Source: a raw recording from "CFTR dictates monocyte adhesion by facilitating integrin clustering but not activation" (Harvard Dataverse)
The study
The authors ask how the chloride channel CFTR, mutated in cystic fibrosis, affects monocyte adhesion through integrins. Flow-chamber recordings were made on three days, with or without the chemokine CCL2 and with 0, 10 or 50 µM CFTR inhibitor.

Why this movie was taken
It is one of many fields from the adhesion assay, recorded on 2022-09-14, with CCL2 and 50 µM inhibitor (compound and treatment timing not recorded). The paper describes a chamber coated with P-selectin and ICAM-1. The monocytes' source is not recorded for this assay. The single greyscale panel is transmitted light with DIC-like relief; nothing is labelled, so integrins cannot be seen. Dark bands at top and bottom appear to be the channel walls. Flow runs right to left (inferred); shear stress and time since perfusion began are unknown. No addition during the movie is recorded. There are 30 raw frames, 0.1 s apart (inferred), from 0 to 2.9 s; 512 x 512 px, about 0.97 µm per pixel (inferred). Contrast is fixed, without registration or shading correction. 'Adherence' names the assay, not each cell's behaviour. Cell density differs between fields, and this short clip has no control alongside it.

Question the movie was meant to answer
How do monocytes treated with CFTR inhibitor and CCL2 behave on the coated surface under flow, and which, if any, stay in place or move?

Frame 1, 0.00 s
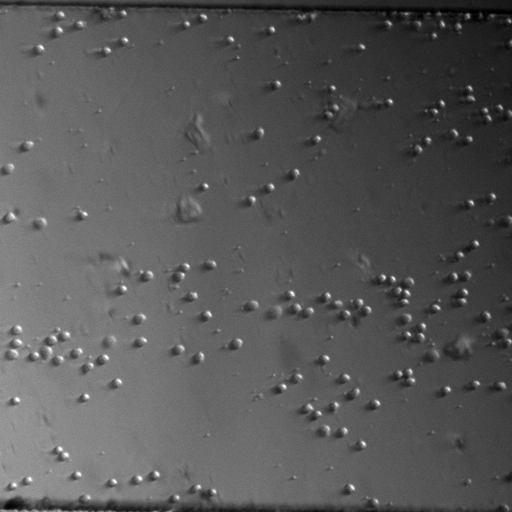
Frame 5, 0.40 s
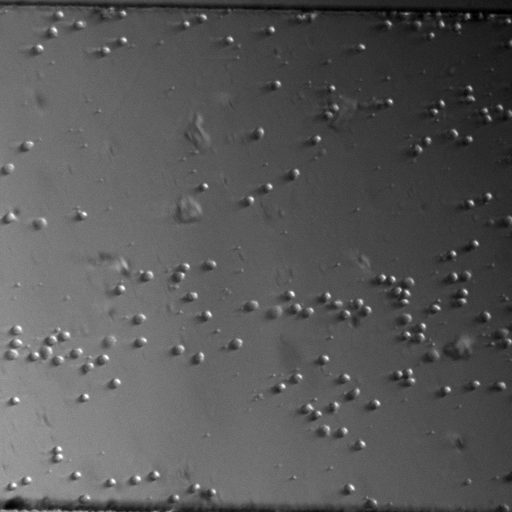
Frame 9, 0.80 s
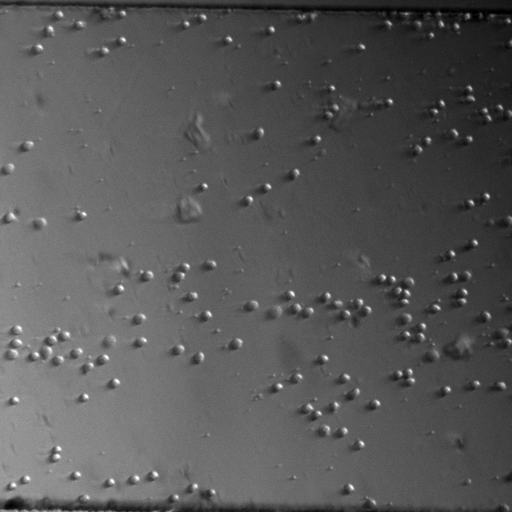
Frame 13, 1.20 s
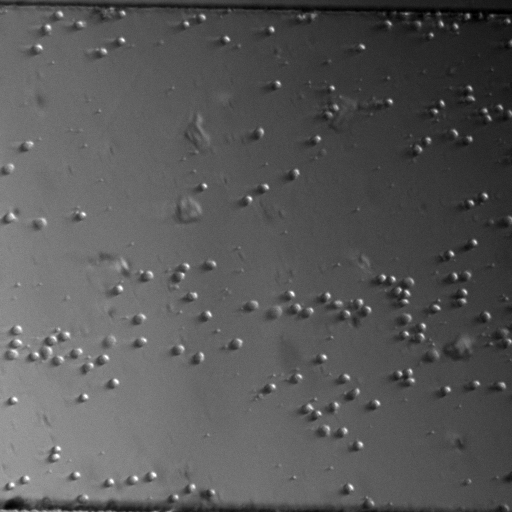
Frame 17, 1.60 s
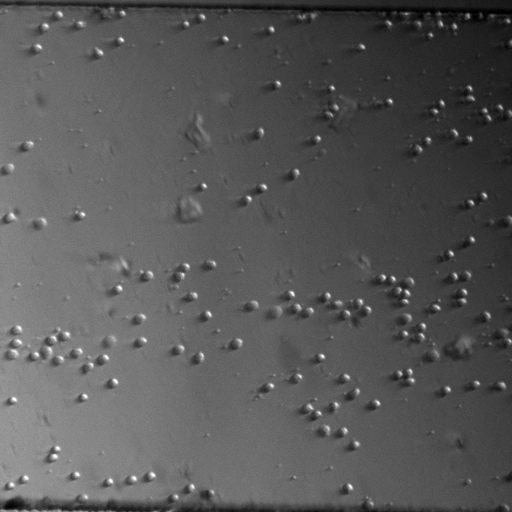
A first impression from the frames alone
Rollers close on held neighbours and seem to slow once about one cell diameter away. Seen: the upstream cell of the upper-middle pair starts roughly 20 um from a nearly stationary neighbour. It reaches about one cell diameter by the end, and its downstream steps shrink from about 2.0 s. The lowest cell of the loose group slips and creeps downstream until it lies beside a held neighbour at about 2.4 s, after which I see little further advance. Established: attached leukocytes can capture or slow others through L-selectin-PSGL-1 contacts or by altering local flow. Inference: groups may grow partly by rollers stalling against held cells, which needs no new capture from the stream. Two cases in under 3 s could be coincidence, and these distances are estimates by eye.

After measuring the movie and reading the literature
Rolling cells do not clearly slow near neighbours
Two rolling monocytes do drift up to held cells as described, but their speed does not fall in step with closeness, and across six fields only 9 of 13 rollers were slower when near a held cell, which chance can explain.

Monocytes rolling on P-selectin and ICAM-1 advance in bursts. The question was whether two of them slowed because they had come close to held cells. Two needed tests cannot be run on these clips: following rollers for minutes, and blocking L-selectin or PSGL-1. The cause of any slowing is therefore untested.

Both approaches are real (2 of 2). Drift is at most 0.2 px and held cells jitter by 0.02 px. The upper-middle roller closes from 22.8 to 11.8 px and the lowest cell from 22.5 to 13.4 px.

Slowing with closeness is seen in neither. The upper-middle cell is fastest at first (7.3 px/s), slowest at about 15-16 px (2.2) and faster again at its closest (about 4). The lowest cell creeps at 2.2 px/s, bursts to 7 as it approaches, and ends at 4.0, above its opening pace, with its neighbour beside its path.

In six fields, with and without CCL2 and inhibitor, 9 of 13 rollers were slower when within 14 px of a held cell ahead, and 9 of 16 within 16 px. The mean change leans towards slowing at all four cutoffs and reaches p 0.05 at one. The test finds an artificial halving of speed with power 0.98 or more, so a strong average effect is excluded for these cells; a 15-25% effect is not.

Some results went against this reading. All three testable main-movie cells were slower within 16 px. Deep drops in speed occurred in 9 of 22 rollers that came within 16 px of a held cell, against 13 of 88 isolated rollers (p 0.014). However, deep rises were equally common in those 22 (9 of 22), and shuffled steps gave 48%. Rollers near held cells are more uneven, not directionally slower. Why is unknown; local coating or disturbed flow could do it.

Outcomes of encounters vary. One roller passes a held cell while accelerating. In field 8 another pauses about 0.4 s behind a held cell and is then gone from the image; detachment is inferred.

The best explanation is the jerky stop-and-go of leukocyte rolling (PMC1839892) in a crowded field. Flow shielding, reported for neutrophil-melanoma pairs (PMC3281875), remains a minor rival. With few bursts per cell in 2.9 s, choosing two cells by eye could produce the impression. The source paper could not be opened; its record and abstract do not address neighbours. The finding should rank low.

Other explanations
1. Weak slowing beside held cells from disturbed flow (reduced drag), about 15%. For: log speed estimates -0.14 to -0.30; side-view PIV and simulation report less drag when cells touch (PMC3281875). Against: not significant over four cutoffs; the upper-middle roller speeds up as it closes; flow was not measured.

2. Cell-cell bonds (L-selectin-PSGL-1), about 4%. For: known in leukocytes. Against: the named pairs end 11.8 and 13.4 px apart while the 1st percentile of nearest spacing is 7.5-8.9 px, so contact is not shown. One field 8 roller reaches 8-9 px behind a held cell, pauses about 0.4 s (frames 22-25) and is gone by frame 27. No blockade.

3. Patchy coating or CCL2-driven arrest acting on each cell separately, about 6%. For: held cells lie in bands along the flow in CCL2 fields, and a local patch could raise variability near held cells. Against: neither named roller arrests; surface density was not measured.

4. Tracking or drift artefact for the two named cells: rejected (drift at most 0.2 px, jitter 0.02 px).

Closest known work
Nearest opened: PMC3281875 (passages), side-view micro-PIV and simulation of melanoma cells with adherent neutrophils. Same: a moving cell nears a held cell under flow; lowered shear or drag is said to favour arrest, with capture downstream of the held cell, not upstream or beside it. Differs: tumour cells and measured flow; here the rollers are upstream or beside and do not arrest. Left as new: nothing established, at most an unproven 15-25% slowing in monocytes.

PMC1839892 (passages): rolling leukocytes show jerky stop-and-go motion and highly fluctuating velocities, in vitro and simulated. Same: the motion seen here.

PMC13685610 (passages): related monocyte adhesion work; no neighbour effect in those passages.

Lead from memory, not found: King and Hammer on multiparticle adhesive dynamics. Secondary capture is established knowledge; checks gave no open paper testing it directly.

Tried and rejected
A within-track link between distance and speed for all neighbours looked significant (rho +0.09, p 0.005). It is a geometric bias: shuffled steps give the same value (0.104 against 0.104 +/- 0.021).

The held-neighbour estimate -0.234 (p 0.075) became -0.158 (p 0.15) on complete tracks. A lost cell in field 8 had been padded as stationary; other incomplete tracks were also dropped.

My first comparison, isolated against near (7 of 10 and 6 of 7 falling to half peak in the main movie; deep drops 2 of 10 and 4 of 7), was too loose and leaned against my reading. A check reruns it on 686 complete mover tracks. Near any cell ahead, held or rolling, deep drops are 48 of 225 against 13 of 88 (p 0.21); near a cell only ahead 16 of 77, only behind 17 of 83 (p 1.0).

A second pair (y243/y254) was set aside: its leader moves 12 px. Passing: one field 5 roller passes a held cell at 9.4 px while speeding to 11.3 px/s; one in NA+50 passes at 8.6 px.

Excerpting: a 2.9 s clip holds only a few bursts per cell, so picking two cells by eye could have produced the impression. No averaging or projection was involved in the frames; 0.5 s windows in my tests can blur brief stalls.

